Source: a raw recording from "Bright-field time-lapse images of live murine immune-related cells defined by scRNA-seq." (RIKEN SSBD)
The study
The depositors filmed single live mouse cells, then isolated each with an automated cell picker and assigned its type by single-cell RNA sequencing. One set covers three cell lines (T cell, leukemia, hematopoietic progenitor), the other primary blood mononuclear cells.

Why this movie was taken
It is one of many recordings pairing a cell's bright-field appearance over time with its sequenced type; it was not chosen for a particular event. This cell was typed as the leukemia line; the three lines were apparently imaged as a mixture (inferred from the file name). Greyscale transmitted light, 20x objective, one focal plane, no reporter: brightness is optical contrast and depends on focus. 30 frames, 1 min apart, 0 to 29 min. Single panel, 32 x 32 µm, 0.08 µm per pixel after 4x bicubic enlargement from 0.32 µm pixels, so fine detail is limited. Fixed contrast; no frames dropped or averaged. The crop seems re-centred on the cell each frame (inferred), so travel cannot be measured and surroundings may shift. Any other cell in view is of unknown type. No treatment or control is recorded; medium, temperature and substrate are unknown.

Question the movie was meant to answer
What do the shape, outline and internal texture of a cell of this line look like over about half an hour, and do they change?

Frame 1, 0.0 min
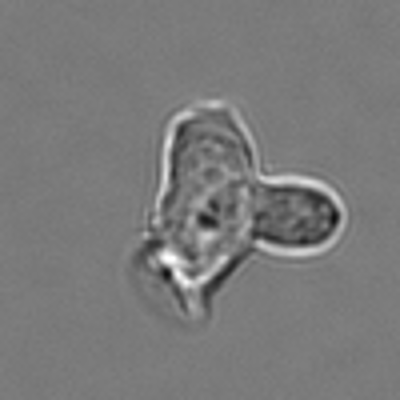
The leukemia-line cell is polarised and deformed rather than resting as a sphere, so its actomyosin cortex is probably doing work. In blood-lineage cells generally, this thin contractile actin layer under the plasma membrane sets shape: myosin II tension rounds the cell, while local actin assembly or local weakening of the cortex lets cytoplasm push out as a lamellipod, a blunt lobe or a bleb. Migrating leukocytes typically carry a lamellipod in front and a uropod, a drawn-out rear, behind [PMC2808253].

Here the main body is about 15 µm long, with a broad, smooth, rounded end and an opposite end that narrows to a short stalk. A blunt lobe about 7 µm long and 5.5-6 µm wide projects from its flank through a slightly narrowed base. Either the stalk or the lobe could be the uropod, and a single frame cannot say which end leads. The lobe's granular cytoplasm argues against a fresh, organelle-free bleb; a small attached second cell is also possible. Dark spots mid-body may be vacuoles or granules, and no nuclear boundary is certain. The strongly refracting material beside the stalk lies partly out of focus and may be a raised membrane fold or attached debris.

With no treatment recorded, the recording probes spontaneous behaviour: whether these lobes persist, retract or are replaced, and whether the interior rearranges with them.

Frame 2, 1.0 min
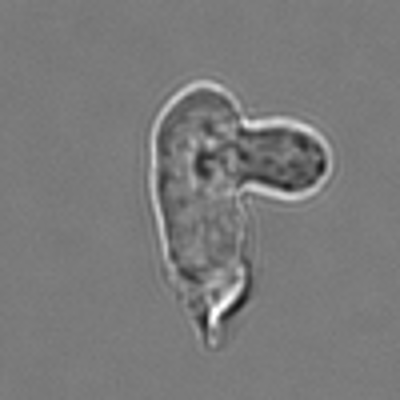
The cell lengthens by pushing out its stalk end, which suggests that this end is protruding rather than being dragged as a tail. From rounded end to stalk tip the cell grows from about 17 to 21 µm within a minute. Measured against the dish background, the stalk tip moves outward by about 5 µm, while the rounded end follows in the same direction by less than 2 µm. Cytoplasm was probably driven into the extending end by actin assembly there, by contraction elsewhere, or by both; rolling or tilting of the cell could contribute.

The flank lobe keeps nearly the same size and is drawn slightly toward the rounded end, so it lags behind the stretching part of the body. The dark mid-body spots stay level with the lobe through this shift, and dark material now bridges toward its base. Both favour a lobe continuous with the body over a second cell, without excluding it. The lobe's steady size argues against rapid net inflow or retraction.

The strongly refracting material has switched sides of the stalk and narrowed, more like a flexible membrane fold or ruffle on the extending end than fixed debris.

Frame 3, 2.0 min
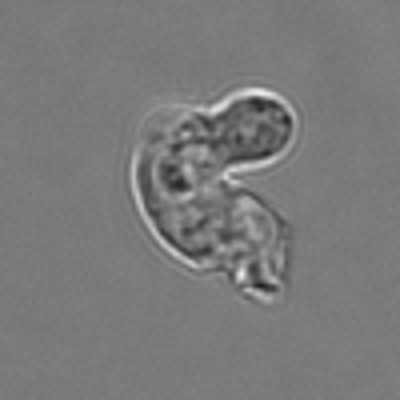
The cell is bending and withdrawing its former rounded end while the body moves on, so contraction is probably strongest on that side. In a minute the body has curled into a C around the cleft below the flank lobe, and its overall length has dropped from about 21 to 17 µm. Against the dish background the rounded end retreats by about 7 µm and the stalk end still creeps outward, so the body shifts by 5-6 µm stalk end first. This reverses the front and rear that its outline might suggest.

The old rounded end has lost its sharply refracting edge, leaving a faint, nearly organelle-free rim. It has probably thinned into a sheet as cytoplasm drained out, though tilt out of focus could look similar.

The lobe stays about 6-7 µm long, and dark strands run from its base into the body, strengthening the case for one continuous cell. It now forms the trailing arm of the C. The stalk has shortened to a blunt, folded stub at the advancing end, perhaps a crumpled, ruffling front. The dark mid-body cluster, now bordered by a bright rim, lies nearer the outer flank, perhaps a vacuole or clustered granules.

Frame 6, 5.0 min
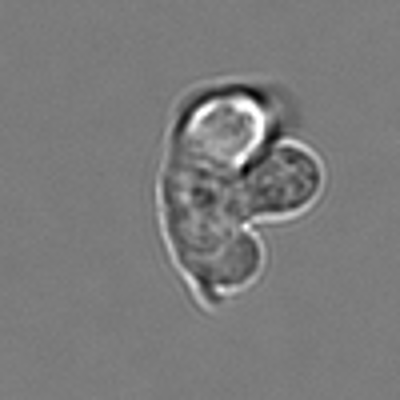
The cell rounds up, re-spreads and pushes out new lobes while crawling with its flank lobe behind, so its cortex is cycling between contraction and local release during locomotion. By 3 min the curled body has contracted into a strongly refracting ball about 9 µm across, with crumpled processes running out of view opposite the lobe. The body moves about 10 µm to reach that point and about 7 µm more by 4 min, and the lobe follows 7-8 µm each time. A trailing lobe that keeps its 6-7 µm form resembles a uropod. By 4 min the body is elongated, about 19 µm with angular ends.

By 5 min the lobe has swung round to the flank, a raised, rounded bulge stands at the trailing end, and a smooth lobe lies at the forward, tapered end. The bulge's reversed edge contrast suggests it lies out of focus. The forward lobe is nearly granule-free and separated from granular cytoplasm by a faint arc. It is probably a bleb, inflated by pressure where membrane left the cortex, with the arc perhaps the old cortex. A lamellar protrusion is possible.

A dark line across the flank lobe's base at 3 and 4 min weakens my case for continuity: it could be a contractile neck or a boundary with a second cell. The dark cluster, visible again at 4 and 5 min, suggests a lasting organelle or vacuole.

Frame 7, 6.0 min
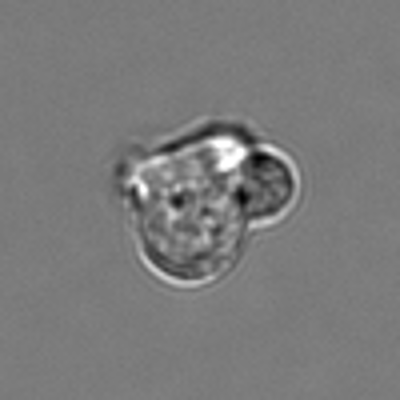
The cell contracts again, drawing both ends into one compact body, so the cortex has swung back from local release to whole-cell tension. Within a minute the body shortens from about 19 to 12 µm and shifts another 4-5 µm along its course. The raised bulge at the trailing side loses its domed outline, leaving a flattened, strongly refracting edge, while the tapered tip and smooth lobe in front give way to a broad, rounded end that advances. Granular cytoplasm now nearly fills that end. The presumed bleb was therefore either retracted by a rebuilt actomyosin cortex or widened and invaded by organelles. In other cells, blebs expand quickly and retract more slowly once an actin cortex has reassembled inside them [PMC7817837]. A small out-of-focus tag on the flank away from the lobe may be a remnant of the earlier protrusions.

The flank lobe persists, about 6 µm wide but protruding only some 4 µm, perhaps because the body partly overlaps it. The body's edge continues toward a dark spot at the lobe's base, and the lobe looks darker inside, which further weakens continuity without proving a second cell. The compact dark spot in the body again fits a lasting organelle or vacuole.

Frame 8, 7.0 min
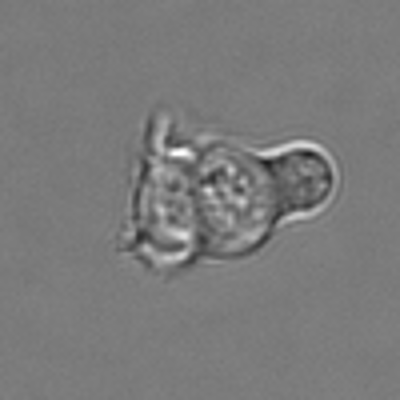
The cell now lengthens and pinches across its body while crawling with the lobe directly behind, so whole-cell contraction seems to have given way to local tension at a waist. The compact body at 6 min becomes a row of three compartments about 16 µm long: an angular leading end, a rounded granular middle about 9 µm across, and the old flank lobe, now nearly in line with them at the rear. The body advances about 5 µm along this axis and the lobe nearly 4 µm. A band of cortical actomyosin could produce the constriction as the front extends. A fold, or two bodies overlapping, is also possible, and nothing here shows the chromosomes or bridge that would establish division.

The lobe's outline now flows smoothly into the middle compartment through a broad neck, without the earlier dark line or spot across its base. This restores the case for continuity and fits a uropod. The leading end bears a thin process about 3 µm long and a small spike at another corner. Because they sit at the front, they are more likely protrusions or forward attachments than parts of a trailing tail. The lone dark spot can no longer be followed among several granules, weakening its reading as a fixed landmark.

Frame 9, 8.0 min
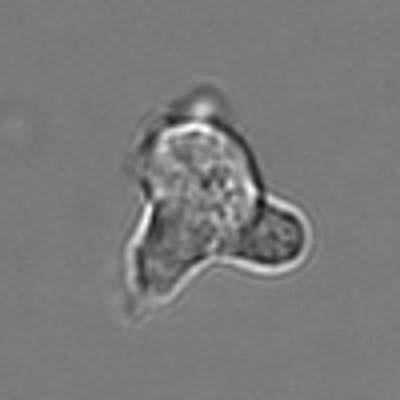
The cell releases its waist, spreads into a three-cornered shape and begins to turn, so the tension that pinched it was brief and has moved elsewhere. Within a minute the angular and middle compartments become one granular body with no furrow between them. That argues against division and fits a passing cortical constriction or a fold that opened out. The body moves on by about 5 µm, and the lobe is pulled along by more than 8 µm.

A blunt arm about 4 µm wide now extends beside the flank lobe on the forward side, ending in a faint tip. Its position fits a pseudopod, filled as actin assembly or shifting cortical tension moved cytoplasm into it, though turning of the cell could also bring it into view.

The lobe is still about 5.5-6 µm wide, and its edge runs unbroken into the arm, supporting one cell. A dark line crosses only part of its base, perhaps a crease or overlap. Arm and lobe share a bright rim and darker interior, whereas the main body shows the reverse edge contrast, so they probably lie at a different height from it. The out-of-focus knob on the body's far end could be the earlier thin process, folded or raised.

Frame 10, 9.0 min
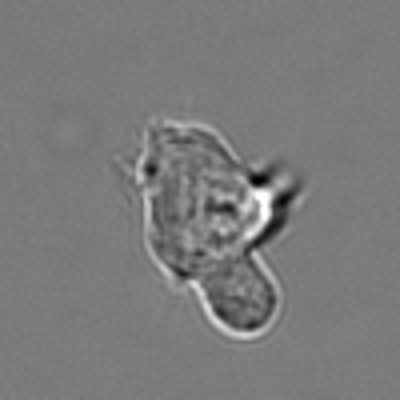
The cell spreads its main body and swings its lobe round behind it, so it is turning as well as reshaping. The lobe moves about 8 µm against the dish background while the body moves only about 3 µm, and the axis from lobe to body rotates by nearly 50 degrees. The three-cornered shape becomes a broad granular body about 13 by 10 µm with a single lobe. Cortical tension has probably collapsed the blunt arm while the body settles flatter. Most of the body's edge now has the same bright rim as the lobe, so the two probably lie at a similar height.

The lobe, about 6 µm wide, is probably the old flank lobe: it and the out-of-focus knob have shifted around the body in the same sense, as a turn would produce. Fine spikes where the arm would then lie face the direction of travel and could be the arm's remnants or small forward protrusions. Alternatively, the arm persisted and the flank lobe was absorbed.

The lobe's cytoplasm joins the body through a neck about 5 µm wide with no line across it, again favouring one cell. The knob now adjoins a sharply refracting flank, probably a raised fold. A dark bar mid-body may be the earlier granule cluster, but its identity is uncertain.

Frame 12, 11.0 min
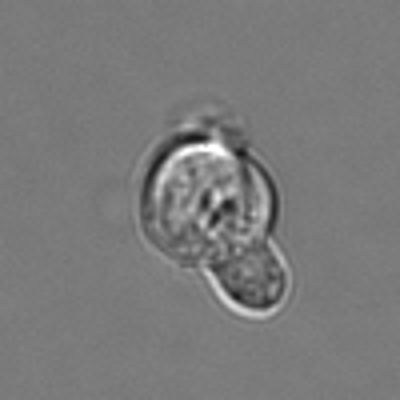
The cell rounds its main body again while moving off on a new course with its lobe behind, so high cortical tension probably acts on the body while the rear lobe is spared. The body travels about 4 µm in each of these minutes, close to the reverse of its course in the first minutes of crawling, and the lobe follows: having turned round, the cell has kept the same rear. The 13 by 10 µm body becomes a near-sphere about 11 µm across by 10 min and holds that size at 11 min. Its edge has largely turned dark outside and bright inside, as expected if it has thickened and risen, whereas the lobe keeps its bright rim.

At 10 min a tapered process about 5 µm long extends from the flank, roughly at right angles to the lobe. It may be a side protrusion or a stretched attachment. By 11 min it is gone, and an out-of-focus tag stands at the leading end instead. A smooth crescent flanks the body beside the lobe, either a shallow bleb or a fold.

The lobe's neck narrows to about 4 µm, then reopens to 5-6 µm with granules across it, favouring one cell over a second cell attached, though overlap could mimic this. Two or three dark spots remain near the body's centre, consistent with a lasting granule or vacuole cluster.

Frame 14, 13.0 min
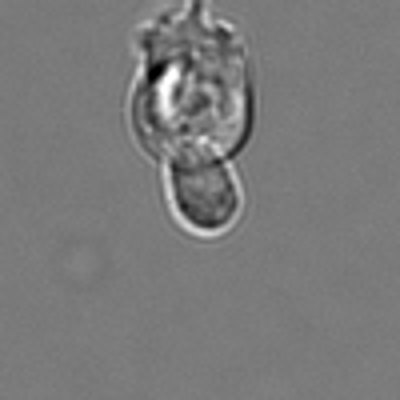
The cell opens its leading end into a ragged, thinner-looking margin and speeds up with the lobe trailing, so actin assembly is probably pushing membrane outward in front while the rear is pulled along. At 12 min the near-sphere has lost its smooth outline and gained internal streaks, with blurred projections at the end away from the lobe. By 13 min that end is in focus, with irregular corners and a central process about 1 µm wide running out of view. The whole cell lengthens from about 16 to at least 19 µm. Because it points forward, the process is more likely a protrusion or a forward attachment than a retraction fibre, though a link to something outside the crop is possible.

A faint background spot falls progressively farther behind the lobed end. The rest of the background texture shifts in step with it, so the spot is not drifting: the cell travels ragged end first, about 4 µm by 12 min and about 9 µm more by 13 min, and the lobe is its rear.

The lobe's neck is broad and granular at 12 min; a dark arc crosses it at 13 min. A contractile neck or overlap would explain its reappearance, so continuity remains unproven. The bright streak beside a dark wedge is probably a steep membrane fold.

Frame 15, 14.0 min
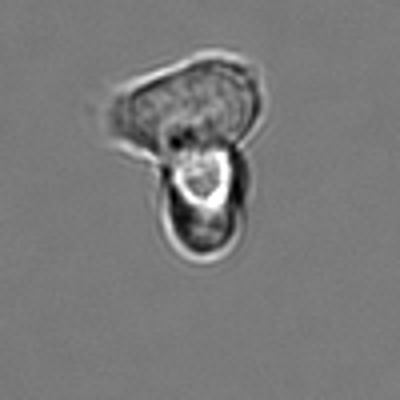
The cell trades its ragged front for a broad, smooth one and surges forward about 11 µm in a minute, dragging its lobe the same distance, so strong spreading in front is probably coupled to contraction behind. The 9-10 µm wide body becomes a spread of about 12 by 8 µm lying across the lobe's axis and across the direction of travel, as a leading lamella would. Its bright rim and even granular interior suggest that it has flattened, probably through actin-driven spreading with contraction at the neck, although tilting could contribute. Nested arcs along one side may be membrane folds or an old cortex.

The thin forward process is gone, so it was probably a short-lived protrusion absorbed by the advance, or a link that has since let go.

The lobe is still about 5.5-6 µm wide, but a strongly refracting U now fills its base, probably a thick, raised fold or bulky cell contents heaped at the neck as the front pulls away. This hides the neck and leaves one cell versus two unresolved. Two dark spots beside the U may be the lasting granule cluster.

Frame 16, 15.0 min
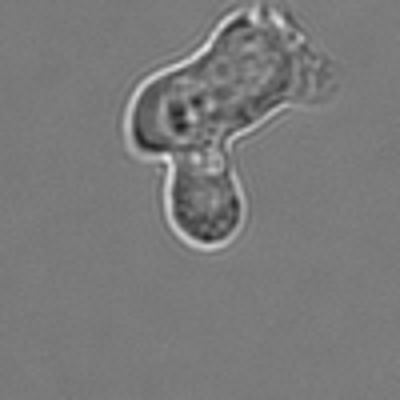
The cell has flattened out the thick material at its neck, stretched its body and advanced another 4-5 µm with the lobe behind, so the pile-up was probably a brief fold or raised bulge that relaxed as cortical tension fell. The refracting U is gone within a minute, and the body lengthens from about 12 to 16 µm, with a bright rim along most of its edge and the lobe's.

The neck, about 4.5 µm wide, now holds small granules or vesicles, and the outline runs through it smoothly. This favours one cell, although a dark line still crosses part of the lobe's base.

One side of the body bulges as a smooth, nearly granule-free cap 2-3 µm deep, bounded inside by a faint arc. It is probably a bleb or an actin-rich protrusion that excludes organelles. The other end, the more forward one, frays into a thin, beaded fringe. Its place at the front makes a ruffled, exploring sheet likelier than retraction fibres, which are normally left behind a cell. The dark cluster persists behind the cap, strengthening the case for a lasting vacuole or granule group.

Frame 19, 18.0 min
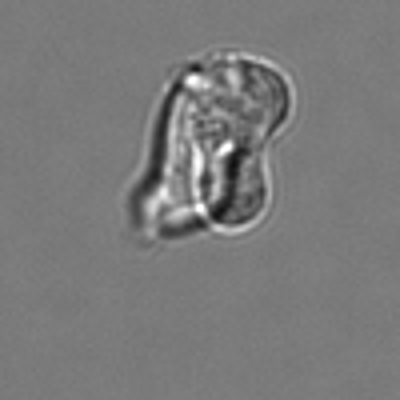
The cell slows and gathers part of its body into a raised mass, then lays out a thick arm beside the lobe, so it is now reshaping in depth as well as in outline. Its body moves about 7 µm by 16 min but only 3-4 µm and then 2-3 µm in the next two minutes, while the lobe behind keeps catching up by 5-7 µm a minute; rear retraction is therefore outpacing the front. At 16 min the frayed end has become a curled, ruffle-like margin with a pointed process beside it, and granules have invaded the smooth cap, whose arc is gone. That fits a bleb or organelle-poor protrusion filling in.

By 17 min a strongly refracting ball about 7 µm across rises over the cap side while a thin sheet remains beneath. Local contraction probably heaped cytoplasm upward there. By 18 min the ball is gone and a steep-edged arm about 13 µm long lies there, perhaps the same mass tipped over; an overlying second cell is not excluded.

The lobe stays about 6 µm wide through 17 min, with a broad, granular neck that favours continuity. At 18 min the arm's edge appears to cross the presumed lobe, so overlap becomes a stronger explanation for the earlier lines across its base. The dark cluster can no longer be followed.

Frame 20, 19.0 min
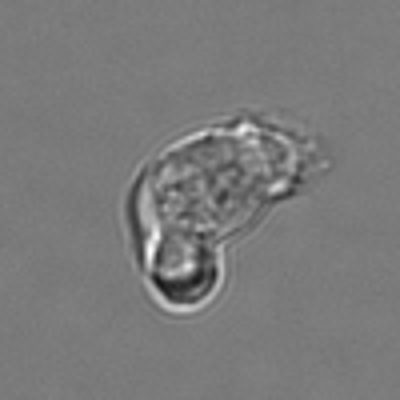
The cell levels out its thick arm and pushes forward again, spreading its contents into one flat, granular body, so the heaped cytoplasm has probably been released into a new extension. Within a minute the arm and its steep edges give way to a body about 14 by 9 µm with a bright rim along much of its edge. The body's centre moves 6-7 µm forward while the lobe moves only about 2 µm, so the front leads and the rear lags. A smooth, raised crescent about 2 µm wide on the flank may be what remains of the arm. Such rapid absorption weakens the idea that the arm was an overlying second cell.

The lobe, about 5.5-6 µm wide, is probably the old one. A rounded, strongly refracting edge again sits inside it, as in the U at 14 min, so the body may bulge over the lobe or fold into its base. Overlap therefore remains likely, and continuity unproven.

At the end away from the lobe, fine beaded processes point in the direction of travel, so they more likely belong to a ruffled, exploring margin than to retraction fibres. A dark mid-body spot reappears, but its link to the earlier cluster is uncertain.

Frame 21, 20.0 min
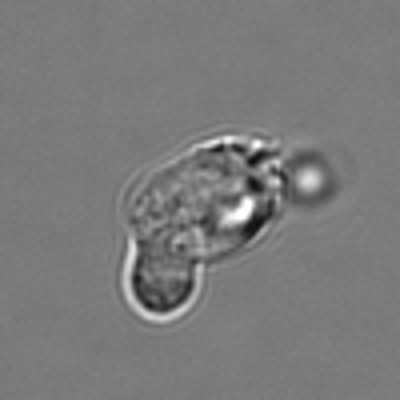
The cell has shifted its thick, heaped region from the lobe to its leading end and slowed, so cortical tension has probably relaxed around the lobe and risen at the forward margin. Body and lobe both move only 2-3 µm. Within this minute the refracting edge inside the lobe and the smooth flank crescent vanish, while an intensely refracting patch about 3 µm long and steep, dark folds appear at the leading end. The fine processes there give way to a crumpled margin, which fits local contraction and membrane folding; tilting of the cell could contribute.

A rounded, strongly defocused object about 2 µm across now adjoins that margin. At the front it is unlikely to be a tail tip; it may be a raised protrusion tip or bleb, or a drifting particle, since no connection is visible.

The lobe is still about 6 µm wide and evenly textured, with a broad neck and no complete line across it. This favours continuity and suggests that the overlap I considered likely at 19 min was at most a temporary fold, although a second cell is not excluded.

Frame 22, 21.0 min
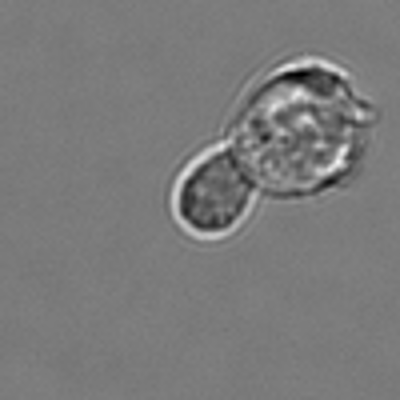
The cell surges about 10 µm in a minute with its lobe directly behind, rounding its body and tightening the base of the lobe, so contraction has probably pulled the rear forward as the front regained its hold. The lobe moves the same distance along the same line. The oblong body becomes a granular oval about 11 by 10 µm, its edge now mostly dark outside and bright inside, as at 11 min, so it has probably thickened. The intensely refracting patch and steep folds relax into a thinner bright strip and a smooth dark cap along the leading margin, perhaps a remaining fold or sheet.

The lobe, still about 6 µm across, now lies in line with the body, as a uropod would. Its neck is about 4 µm wide, and a nearly complete dark line crosses it. That reopens the choice between a contractile ring-like neck, overlap and an attached second cell, which would also be towed behind.

A short process about 2 µm long replaces the defocused object, which may have been this tip, raised. Dark spots near the neck may be the old cluster.

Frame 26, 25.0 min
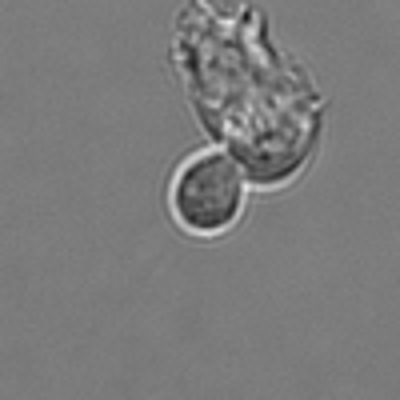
The cell crawls on for two minutes and then nearly stops, while its main body keeps cycling through spreading, elongation, contraction and re-extension, so cortical activity continues after net movement fails. The body moves 5-6 µm a minute at 22 and 23 min with the lobe close behind, then about 2 µm a minute at 24 and 25 min, when the lobe is almost stationary. By 22 min the leading margin has opened into ragged processes. By 23 min the body lies across the lobe, about 17 µm long, with a rounded, granule-poor end that suggests a bleb or organelle-excluding protrusion. It contracts to an oval by 24 min, then lengthens to at least 15 µm by 25 min, its crumpled end leaving the crop.

The lobe's outline and granular cytoplasm pass through a 4 µm neck at 22-23 min, again favouring one cell. The neck then narrows to about 3.5 µm with a boundary across it: constriction, overlap or contact with a second cell remain possible.

A faint line runs back from the lobe along the route just travelled and stays fixed to the dish, plain from 23 min. It is probably a retraction fibre or membrane trail, such as migrating cells leave in their wake [PMC9786993], and may even hold the rear back.

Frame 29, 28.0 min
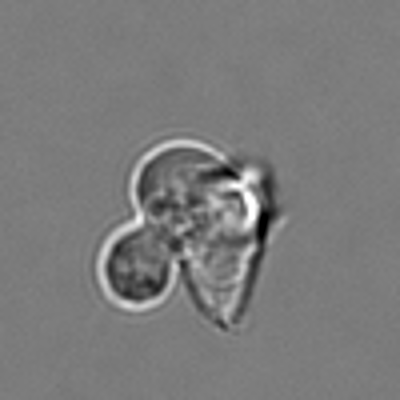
The cell stays almost in place while it contracts, re-extends along a new axis and then folds into three arms, so cortical tension is still shifting from place to place without producing travel. The lobe moves only about 0.5-1.5 µm a minute and the body 1-3 µm, much of that from its change of shape. By 26 min the body has drawn in to an oval about 13 by 10 µm with a strongly refracting, raised flank. By 27 min it has stretched to about 19 µm across the lobe's axis, with the lobe on its side; protrusions pulling two ways at once would explain the lack of progress, though the rear could also be held by the trail behind it. One end is smooth and granule-poor, with a curved inner line that could be the old cortex or a nuclear edge. By 28 min that end is probably the rounded cap about 8 µm wide, a large bleb or an organelle-excluding protrusion. A tapered arm about 6 µm long has formed opposite, beside a steep fold that suggests local contraction.

The lobe stays about 6 µm wide. A dark boundary crosses its base at 26 min, but by 28 min the neck is granular, about 4 µm wide and has no complete line, again favouring one cell without excluding overlap.

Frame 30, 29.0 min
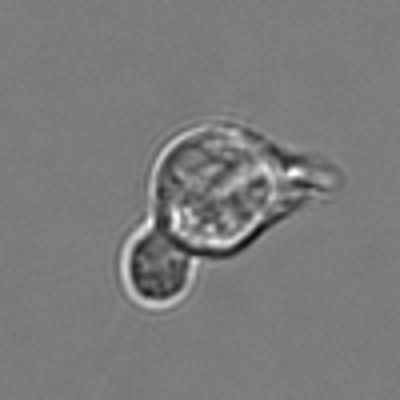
The cell gathers its three arms into one compact body and starts to move again, with the lobe still behind, so cortical tension has probably risen over the body as a single front regains control. Within a minute the tapered arm and steep fold disappear, and the body shifts 4-5 µm away from the lobe, which follows by about 2 µm. A granular body about 10-11 µm across tapers into a process about 5 µm long. It points sideways to the motion and broadly away from the lobe, so it is more likely a side protrusion, the displaced arm or a lingering attachment than a new tail. Granules and streaks now fill most of the area where the smooth cap probably lay, which fits organelles entering a bleb or protrusion, though turning could contribute.

The lobe narrows slightly, to just under 6 µm. The body's dark edge crosses most of its base, as if the thickened body overhangs it, yet along one side a thin margin runs unbroken from body to lobe. Overlap on a continuous cell fits best, but a second cell is still not excluded.

Over 29 min, then, the body has reshaped almost every minute, yet the cell has kept one polarity: a lobe of about 6 µm has stayed at its rear through spurts, a turn and a pause. That shows spontaneous amoeboid crawling with a uropod-like rear, without evidence of completed division.

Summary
This leukemia-line cell crawls like an amoeboid leukocyte: its body changes shape almost every minute while a lobe about 6 µm wide stays at its rear. Followed against the dish background, its body covers roughly 140 µm of path, some of it from shape change, and ends about 43 µm from its start. It averages 5-6 µm a minute until 23 min, with spurts of about 9-11 µm at 3, 13, 14 and 21 min. It turns round between about 5 and 10 min, nearly stalls from 24 to 28 min and moves again at 29 min.

Its actomyosin cortex probably alternates between contraction and local release as it goes. The body curls (2 min), rounds to about 9 µm (3 min), re-spreads (4-5 min), contracts (6 min) and pinches (7 min). The pinch opens by 8 min, which argues against division. The body is near-spherical at 10-11 min, ragged-fronted at 13 min and broadly spread at 14 min. A strongly refracting ball rises at 17 min and is gone by 18 min. Spreading, contraction and elongation follow to 28 min, and at 29 min the body is compact with a side process.

In every one-minute step longer than 3 µm the body moved away from the lobe, so the lobe is probably a uropod. Its base sometimes looks open and sometimes crossed by a dark line, so an attached second cell towed behind is not excluded. Cortical tension is inferred, since nothing here labels actin or myosin.

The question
Partly answered. The body has no typical outline: it is elongated at 0 min, three-compartmented at 7 min, ragged-ended at 13 min, oblong at 20 min and round with a process at 29 min. Its edge switches between bright-rimmed and dark-rimmed, probably as it flattens and thickens, and folds, smooth caps and dark spots come and go inside. The lobe is steady: its width stays between 5.3 and 6.2 µm, with a bright rim and usually a dark, granular interior.

Two of three other recordings of this line also show a lobed cell; the third is a larger, rounder cell without one that hardly travels. A progenitor cell carried a similar, smaller knob, so the lobe varies within the line and is not unique to it. These few cells cannot define what is typical. One focal plane cannot separate reshaping from tilting. Travel can be recovered only because the faint background pattern can be followed, and it assumes that the stage stayed put; the non-travelling cell typically shifts only about 1 µm a minute on the same measure.

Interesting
1. A lasting rear under a changing body. The lobe stays behind through spurts and a turn, as a uropod does in migrating T cells [PMC2808253] and in motile leukemic B-cell lines [PMC9763939]. Confidence is high that it trails, and moderate that it is part of this cell. Bleaching a cytoplasmic dye in the lobe would test continuity, and nuclear dye would reveal a second cell, which could also affect the sequencing.

2. Protrusive margins form in front. Ragged or crumpled edges at 7, 13, 19 and 22 min lie on the side toward which the cell is moving, so they are more likely ruffling fronts than withdrawing tails. A faint line left along its route, plain from 23 min, is probably a true retraction fibre or membrane trail. Confidence is moderate to high; actin and uropod markers would confirm it.

3. Smooth, granule-poor ends at 5 and 15 min become granular within a minute, as expected of blebs filling with organelles. Confidence is low to moderate, since tilting could mimic this. Imaging membrane and actin every few seconds, with and without myosin inhibition, would separate blebs from actin-driven protrusions.

